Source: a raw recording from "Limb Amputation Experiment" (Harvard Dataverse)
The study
The authors image the ventral nerve cord of living adult flies repeatedly over days through an implanted dorsal thoracic window. Here ten adult females were followed from day 1 to day 15: five intact controls and five with the left front leg removed.

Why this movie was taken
It is one amputated fly of the set, to be compared with controls. Genotype Act88F-Rpr/+; iav-Gal4/UAS-GFP. White is GFP in chordotonal (proprioceptive) sensory axons in the front-leg (T1) region; it shows structure, not activity. The leg was cut at the thorax-coxa joint after frame 1, on day 2 just before that day's stack (exact time unknown). Two-photon, under CO2; 15 frames, frame N is day N; recorded frames span 0 to 13.8 days; frame 6 is black (no data). Each frame is a standard-deviation projection of 101 planes 1 um apart, aligned; black margins lay outside the field. Fixed contrast, gamma 0.65, no bleach correction, constant gain. 0.472 um/pixel (272 x 181 um). Inferred orientation: anterior up, fly's left on image left. Bleaching, remounting and optical access can change brightness or apparent shape, even on one side, in either group.

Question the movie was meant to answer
Does the GFP-labelled axon signal on either side change over the two weeks around amputation, and if so where and when?

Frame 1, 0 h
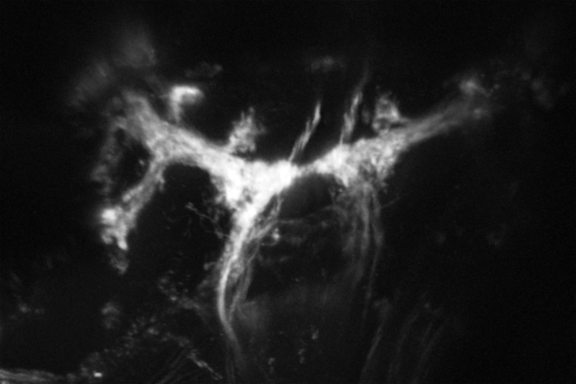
Chordotonal neurons are stretch and vibration sensors whose cell bodies sit out in the leg, where the femoral chordotonal organ reports the position, movement and vibration of the femur-tibia joint. Their axons travel through the leg nerve into the front-leg neuromere and synapse there on circuits that control posture and walking. iav-Gal4 drives GFP in these neurons, so the signal shows where labelled axons are, not whether they fire. Act88F-Rpr kills the flight muscles, which clears space for the window.

On day 1 the leg is still attached, and both sides hold continuous axon tracts. Each enters from the anterolateral side, runs toward the midline and widens into a dense, branched terminal field, with short side branches. Fine bundles near the midline continue anteriorly, probably toward the brain, and others run posteriorly; some may come from chordotonal organs outside the front legs.

Cutting at the thorax-coxa joint will separate the left leg axons from their cell bodies, so they are expected to degenerate, while the right side serves as an internal comparison. The left tract is already brighter and thicker before injury, perhaps from tilt or optical access, so each side must be judged against its own baseline.

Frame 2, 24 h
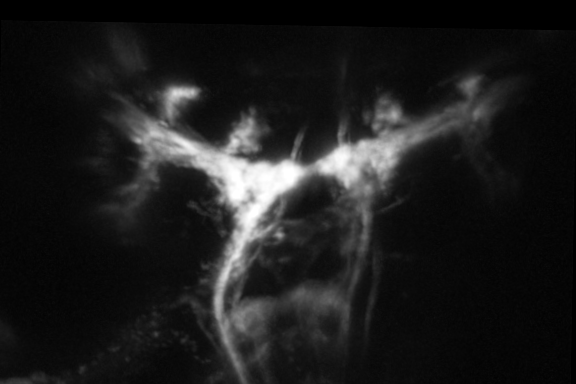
The left leg's chordotonal axons have now been cut off from their cell bodies, but their central parts still look intact: the left tract runs unbroken to the midline, and its terminal field remains dense and bright, with no beading or gaps. This fits the short time since the cut. In other fly axons, severed segments hold together for hours to about a day while NMNAT runs down and dSarm becomes active. Fragmentation follows, then glia clear the debris over days. GFP already in the axon should persist until then, so brightness does not show that these axons still work.

The posterolateral branch on the left has faded and lost its bright clumps. Early damage is possible, but a faint matching branch has appeared on the right, and the anterior bundles look shorter on both sides, so altered tilt or depth is more likely. Diffuse signal near the posterior midline probably has the same cause.

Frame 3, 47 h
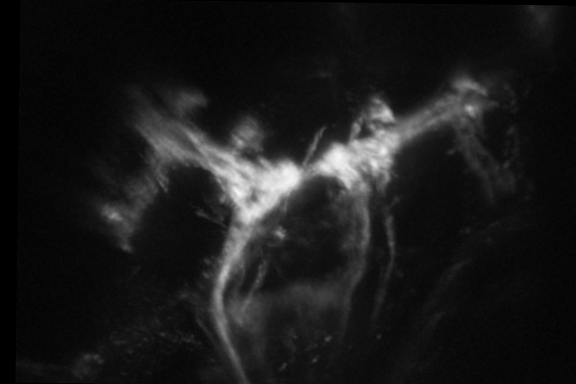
The severed left axons may be starting to break down, about a day after the cut, but they have not visibly fragmented. GFP has roughly halved along the left tract and fallen by about a fifth in its terminal field, where separate strands now show within what was a nearly solid bright mass, while the intact right tract and terminals have hardly dimmed. Loss on the cut side at this time fits early Wallerian degeneration, when dSarm-driven NAD+ loss is expected to precede cytoskeletal collapse.

The tuft of branches anterior to the left terminal field has lost about 40% of its signal while its right partner brightened. In two intact flies of this set the left tuft keeps pace with the right at this age, so some of this may be injury. Its blur, and the clearer right anterior tuft and posterolateral branch, also suggest a tilt favouring the right. The left posterior bundle dimmed too, though it may include axons from uninjured organs. The left tract still reaches the midline without clear gaps or beads.

The left posterolateral branch has regained some bright clumps, supporting the earlier view that its fading was not axon loss.

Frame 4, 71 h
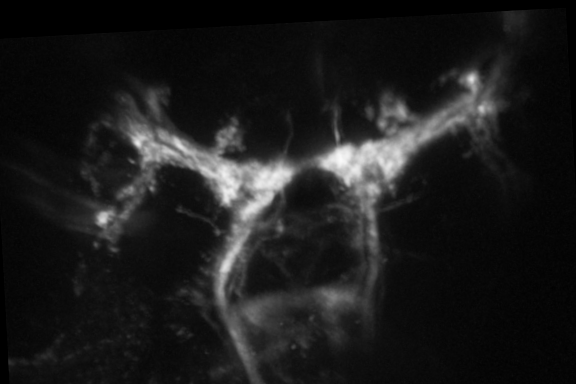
Two days after the cut, the severed left axons have not collapsed as a whole, but some fine terminal branches are probably being lost. The tuft anterior to the left terminal field has shrunk to separate clumps with less than half its day-one brightness, while the right tuft is about where it started. The neighbouring left tract has meanwhile doubled in brightness since 47 h. Cut axons receive no GFP from their cell bodies, so that rise reflects better optical access, and a tuft that did not recover with it points to real loss.

The left tract reaches the midline unbroken. Its strands are clumpier than those of the intact right tract, which could be early fragmentation or sharper focus. The left terminal field has become patchier and now only equals the right, with a darker cleft between its lateral and medial parts. A rounder dark patch lies in the intact right field, so an unlabelled gap alone is not a sign of injury.

Other front-leg axons can go faster: severed gustatory axons are gone from this neuromere within 48 h (PMC5565368). These chordotonal axons may degenerate more slowly, GFP may persist in packed fragments that glia have not cleared, or uninjured axons may share the tract.

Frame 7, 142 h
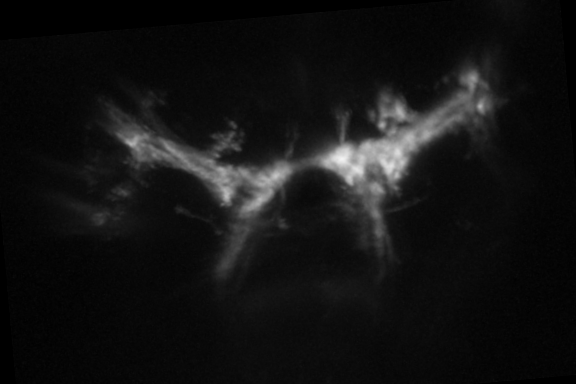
The severed left axons are losing labelled terminal branches, about five days after the cut. The tuft anterior to the left terminal field goes first: it halves again by 95 h and is about a seventh of its day-one brightness at 142 h, while the right tuft is unchanged. In two intact flies of this set the left tuft stays far brighter relative to the right at these ages, so cut-side degeneration, with glia removing debris, fits better than bleaching or remounting.

The terminal field follows. At 95 h it was still dense and close to the right in brightness. By 142 h it has dimmed to about two thirds of the right, with dark gaps between strands, though one day has no data. The left posterolateral branch has also faded to scattered grains. The left tract nevertheless remains fibrous and unbroken, so its axons probably degenerate more slowly, or surviving axons of uninjured organs share the path.

Both posterior bundles fade out at a similar level, and the diffuse posterior midline signal has nearly vanished. Injury to one leg would not explain this, so tilt, depth or poorer optical access probably does, and may have exaggerated the dimming of the left field.

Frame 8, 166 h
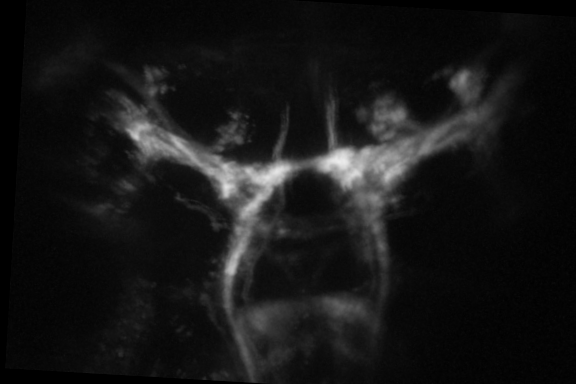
Six days after the cut, the left tract and terminal field still hold much labelled axon material, but the finer branches have not come back. The tract and field are brighter than at 142 h, and the tract is fibrous and continuous to the midline. Severed axons receive no new GFP from their lost cell bodies, and regrowth in one day is implausible, so poor optical access caused much of the 142 h dimming there. The anterior tuft stays under a quarter of its day-one brightness, and the posterolateral branch at about a tenth, even though the left side is now seen well. Their loss is therefore probably real. The cleft within the left terminal field also persists.

The posterior bundles now run much farther on both sides, the left one brighter, and the paired anterior fibres and diffuse posterior midline signal have returned. Axons of uninjured organs probably contribute to these longitudinal bundles. The sharp brightness step in the left bundle is not a break, since the axons continue beyond it.

The intact right tract and tufts have meanwhile dimmed and blurred, suggesting a tilt favouring the left. The near match of the two terminal fields today therefore flatters the left, which was clearly the brighter before the cut.

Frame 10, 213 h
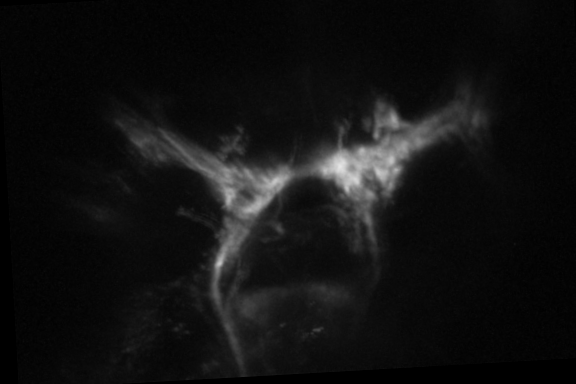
Eight days after the cut, the left axons are probably slowly losing labelled material, but they have not collapsed. Over two days the left tract has dimmed, most at its lateral end, and its terminal field has lost over a quarter of its signal, falling to about 70% of the intact right field, which stayed bright and dense. The cleft in the left field has persisted across successive days as a dark hole bounded by strands, so local thinning of terminal branches is plausible. The posterolateral branch is now barely detectable, and the anterior tuft is a faint cluster of grains.

The left tract looked granular at 189 h, as fragmenting axons might, and streaks into long strands now that the view is softer. Blur can merge fragments, so the smoother look does not show that the axons are whole; the left tract remains grainier than the right on both days.

Both sides have lost their outermost anterior tufts and most of their anterior fibres, mainly by 189 h, and the uninjured right posterior bundle has faded too. Tilt or depth therefore probably explains part of the left dimming. The left posterior bundle persists, consistent with axons from uninjured organs.

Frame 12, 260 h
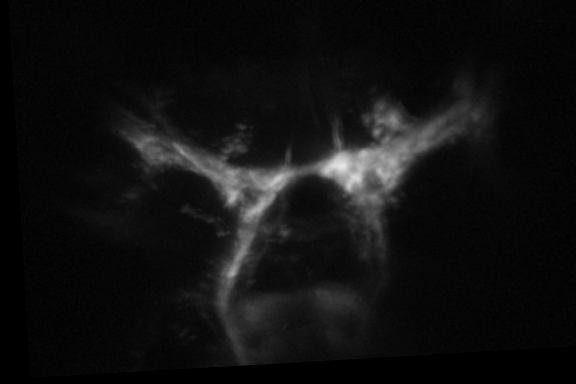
Ten days after the cut, the left axons still have not collapsed, and the loss has levelled off: the left terminal field is no dimmer than at 213 h, and at 260 h is again about 70% of the right. The anterior tuft and posterolateral branch remain almost gone. What is left may be slowly cleared debris, slowly degenerating axons, or uninjured axons that were never cut.

The left tract and terminal field looked clumpy at 237 h, and by 260 h form a continuous, softer tract to the midline. Sharpness changes from day to day, but on both days the left side is the grainier one, the reverse of its state before the cut. In two intact flies of this set the left terminals stay smoother than the right at this age, so fragmentation may contribute to the texture.

The left terminal field is narrower where it joins the posterior bundle, so some branches may have thinned. The intact right field still contains its own rounder dark gap, so the left cleft alone is weak evidence for local branch loss.

A bright strand along the medial edge of the left field runs on into the left posterior bundle, perhaps carrying axons from uninjured organs, which could explain the lasting signal.

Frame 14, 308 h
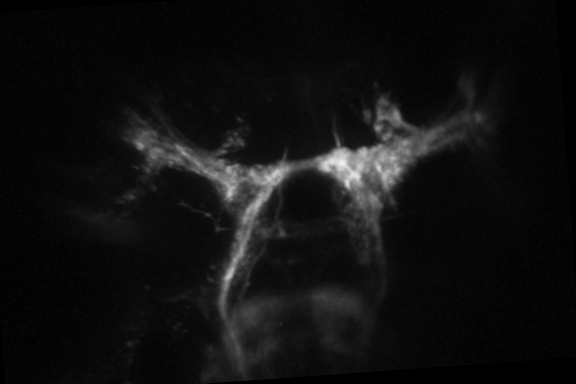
Nearly twelve days after the cut, the left side still holds labelled axons. The clearer detail lets me separate them better, although little has changed biologically: the left terminal field keeps the brightness it had at 260 h, about 70% of the right. Fine structure sharpened on both sides, mostly after 284 h, so better optical access explains it more simply than growth. A thin fibre descending from the medial left field, and faint fibres crossing the midline behind it, were already dimly present at 260 h.

The left terminal field and lateral tract look granular, and so does the intact right field, where the grains are probably presynaptic swellings and overlapping fine branches. The left grain is coarser relative to its brightness, however, although the left was the smoother side before the cut, and intact flies of this set keep a smoother left field at this age. Some left grains may therefore be fragments or thinned branches.

The strand along the left field's medial edge stands out as smooth and continuous into the posterior bundle, while the terminal area lateral to it is dimmer and finely textured. This would fit axons from uninjured organs persisting beside degenerated leg terminals, but GFP cannot identify their origin. The long strands surviving in the left tract also leave unusually slow degeneration possible.

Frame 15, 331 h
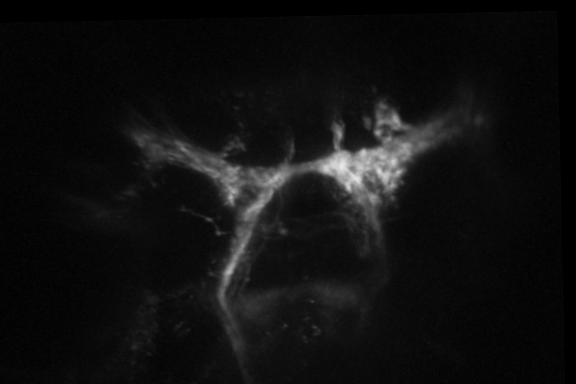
Almost thirteen days after the cut, the left side still holds a continuous labelled tract, terminal field and posterior bundle, so complete clearance of the labelled axons has not occurred. Over this last day the left tract, anterior tuft and terminal field dimmed, and the cleft between the lateral terminals and the medial strand became clearer. The lateral end of the intact right tract also faded, and anterior midline fibres thickened on both sides, so altered depth or tilt explains part of this. The smooth medial strand still runs into the posterior bundle, as axons from uninjured organs might.

Across the movie, the left terminal field began about 1.4 times as bright as the right and ends at about half of it. The left anterior tuft has lost some 90% of its signal and the posterolateral branch nearly all of it, while the right terminals lost only about 15%. In two intact flies of this set both structures stay bright on the left for two weeks, and the left terminals keep at least about their starting lead over the right. Loss of severed leg axons is therefore the best reading: anterior tuft first, within about three days of the cut, then posterolateral branch and terminals. The left lateral tract also dims in intact flies, so it is a poor guide.

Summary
Front-leg chordotonal neurons sense leg position, movement and vibration. Their axons enter the front-leg neuromere and widen into terminal fields near the midline, which the GFP outlines. At 0 h both sides were intact, with the left brighter and thicker. The cut before 24 h separated the left leg axons from their cell bodies, so Wallerian degeneration and glial clearance were expected.

The left side degenerated in parts rather than all at once. It looked whole at 24 h. The tuft of branches anterior to the left terminal field dimmed at 47 h, had lost about three quarters of its signal by 95 h, and never recovered. The posterolateral branch was down to scattered grains by 142 h and nearly gone by 213 h. The terminal field equalled the right at 71 h and was consistently duller from 189 h, with a persistent cleft and a grainier texture than the right. The tract dimmed and recovered with optical access but stayed continuous, and a medial strand still ran into the left posterior bundle at 331 h. Loss of severed leg axons beside surviving axons of uninjured organs fits best.

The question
Yes: labelled signal falls on the amputated left. The anterior tuft goes first, between 24 and 95 h, then the posterolateral branch and the terminal field. The left terminals start about 1.4 times as bright as the right, match them at 71 h, and settle at about 0.5 to 0.8 of them from 189 h. The right terminals lose only about 15% over the movie.

Other flies of the set support injury as the cause. In two intact controls the left tuft and posterolateral branch stay bright to the last day, and the left terminals remain about 1.4 to 2.5 times as bright as the right. In three other amputated flies the left tuft dims early and the posterolateral branch thins or breaks into grains. Left terminals lose ground to the right in two of them; the third is too dim at the end to judge. Not all change is injury: intact flies also lose signal overall, most strikingly in the left lateral tract, and the 142 h dimming of the tract and terminals here was largely optical. The exact day of onset is uncertain because the left side was blurred at 47 h.

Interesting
First, labelled tract persists almost thirteen days after the cut. Severed front-leg gustatory axons vanish from this neuromere within 48 h (PMC5565368), and young olfactory tracts are gone by ten days (PMC5034330). Degeneration may be slow, debris may linger, or uninjured axons may share the path. I am confident of the persistence, not its cause. Labelling only femoral chordotonal axons, with and without dSarm or Draper, would separate these.

Second, the left medial strand and posterior bundle may carry axons from wing, haltere or other leg organs. The bundle dims by a little over half, close to its loss in intact flies. In several other flies, cut and intact, a labelled nerve joins it from the side behind the front-leg neuromere and persists. iav-Gal4 does label the chordotonal organ of the wing radius, though not that of the tegula (PMC12975126). Confidence is moderate; removing those organs would test it.

Third, the fine branches fade before the tract. Terminal branches may break down or be cleared first, or they may contain only leg axons, so nothing masks their loss. This is a guess; labelling the femoral subtypes separately would test it.

